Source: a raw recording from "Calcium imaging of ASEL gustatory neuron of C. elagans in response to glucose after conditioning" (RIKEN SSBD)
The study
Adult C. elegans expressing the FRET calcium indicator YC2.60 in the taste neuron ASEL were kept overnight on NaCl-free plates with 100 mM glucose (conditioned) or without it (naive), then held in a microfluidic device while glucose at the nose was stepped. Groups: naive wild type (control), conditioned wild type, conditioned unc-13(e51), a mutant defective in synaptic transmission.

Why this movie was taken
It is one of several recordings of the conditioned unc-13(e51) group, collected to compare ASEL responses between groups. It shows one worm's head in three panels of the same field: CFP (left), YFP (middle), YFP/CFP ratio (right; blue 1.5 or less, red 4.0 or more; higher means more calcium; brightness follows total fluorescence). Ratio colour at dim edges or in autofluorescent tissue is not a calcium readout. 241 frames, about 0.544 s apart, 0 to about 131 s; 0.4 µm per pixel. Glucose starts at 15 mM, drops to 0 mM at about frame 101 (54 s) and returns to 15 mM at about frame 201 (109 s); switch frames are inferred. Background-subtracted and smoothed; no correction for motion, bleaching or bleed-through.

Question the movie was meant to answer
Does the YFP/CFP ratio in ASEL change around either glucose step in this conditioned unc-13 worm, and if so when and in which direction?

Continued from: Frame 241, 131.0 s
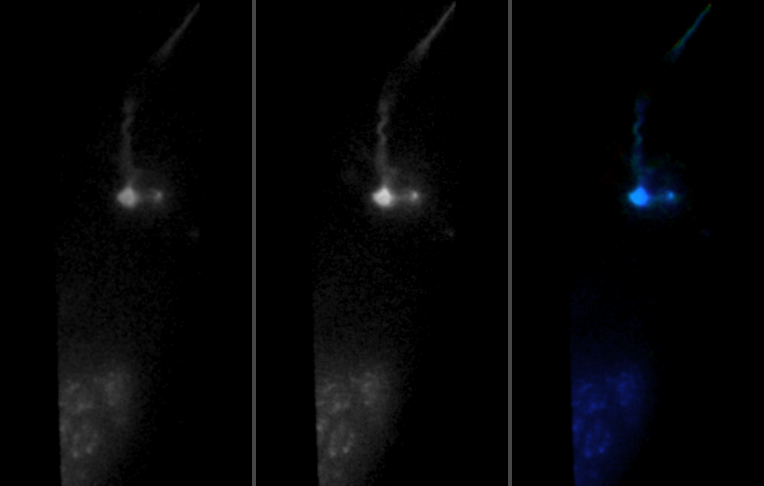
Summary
ASEL, a taste neuron with its sensory ending at the nose, responds to glucose removal with a calcium rise. In YC2.60, calcium binding increases energy transfer from CFP to YFP and so raises the ratio. In 15 mM glucose, the soma's ratio settled slightly after the start, then wavered around 1.9 to 54.0 s. It began to rise at 54.6 s, just after the inferred removal, and was near the top of the scale, about 3.8, by 57.9 s. It held high until about 83 s apart from brief dips near 60 and 70 s, dipped for longer at 89 s, recovered by 95 s, then fell in swings from 98 s. From 107.0 to 112.4 s it dropped across the inferred glucose return without steepening, reached its baseline of about 1.9 by 118 to 123 s and stayed low to 131 s.

Removal probably depolarises ASEL and opens calcium channels; adaptation, returning glucose or both may then let pumps restore low calcium. Head tissue moved throughout, including a large backward pull at 125.0 s, without consistently tracking the ratio.

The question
Yes for removal: the ratio roughly doubles, starting between 54.0 s (frame 100) and 54.6 s (frame 101), halfway by about 55.3 s, and reaching its plateau by about frame 107. CFP dimmed as YFP brightened and the gut showed no step, supporting a real calcium rise. For the return, the movie answers only partly. The ratio falls from 107.0 to 112.4 s (frames 197 to 207) and no rise follows, but its lasting fall began in swings at about 98 s (frame 181), so glucose suppression and adaptation cannot be separated in this worm. In two other conditioned unc-13 recordings the ratio stayed well above baseline until 107 to 110 s and then fell to or below it, which favours a part for the returning glucose. Inferred switch times limit latency estimates. One unc-13 worm shows that the removal response does not require normal UNC-13, not how groups compare or whether conditioning created it; one naive wild-type recording also rose on removal.

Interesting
First, ASEL's calcium dipped, rebounded and swung before the inferred glucose return. This could be intermittent calcium entry as sensory drive or channels adapt. I am fairly sure of the swings, unsure of the cause; one conditioned wild-type recording shows similar dips and rebounds, so they are probably not peculiar to unc-13. Longer zero-glucose periods, with logged valve times and electrical recording, would test it.

Second, the soma came back to its pre-removal level by 123 s and ended about 7% below it, but that last loss came during the pull at 125 s and persisted. Its timing fits a change of focus or rotation, or a small calcium fall, better than gradual YFP bleaching or suppression by glucose; confidence is moderate. Motion-corrected recordings and a calcium-insensitive FRET control would separate these.

Third, the abrupt pull at 125.0 s, which moved the soma by about 23 µm, straightened the dendrite without raising soma calcium. ASEL may be insensitive to such deformation, with dendritic slack limiting strain. I am confident that no large rise occurred, but not that ASEL lacks mechanosensitivity: the pull was brief and local dendritic signals could be missed. Controlled stretch or pressure pulses, with matched-osmolarity solutions and with and without glucose steps, would test it.

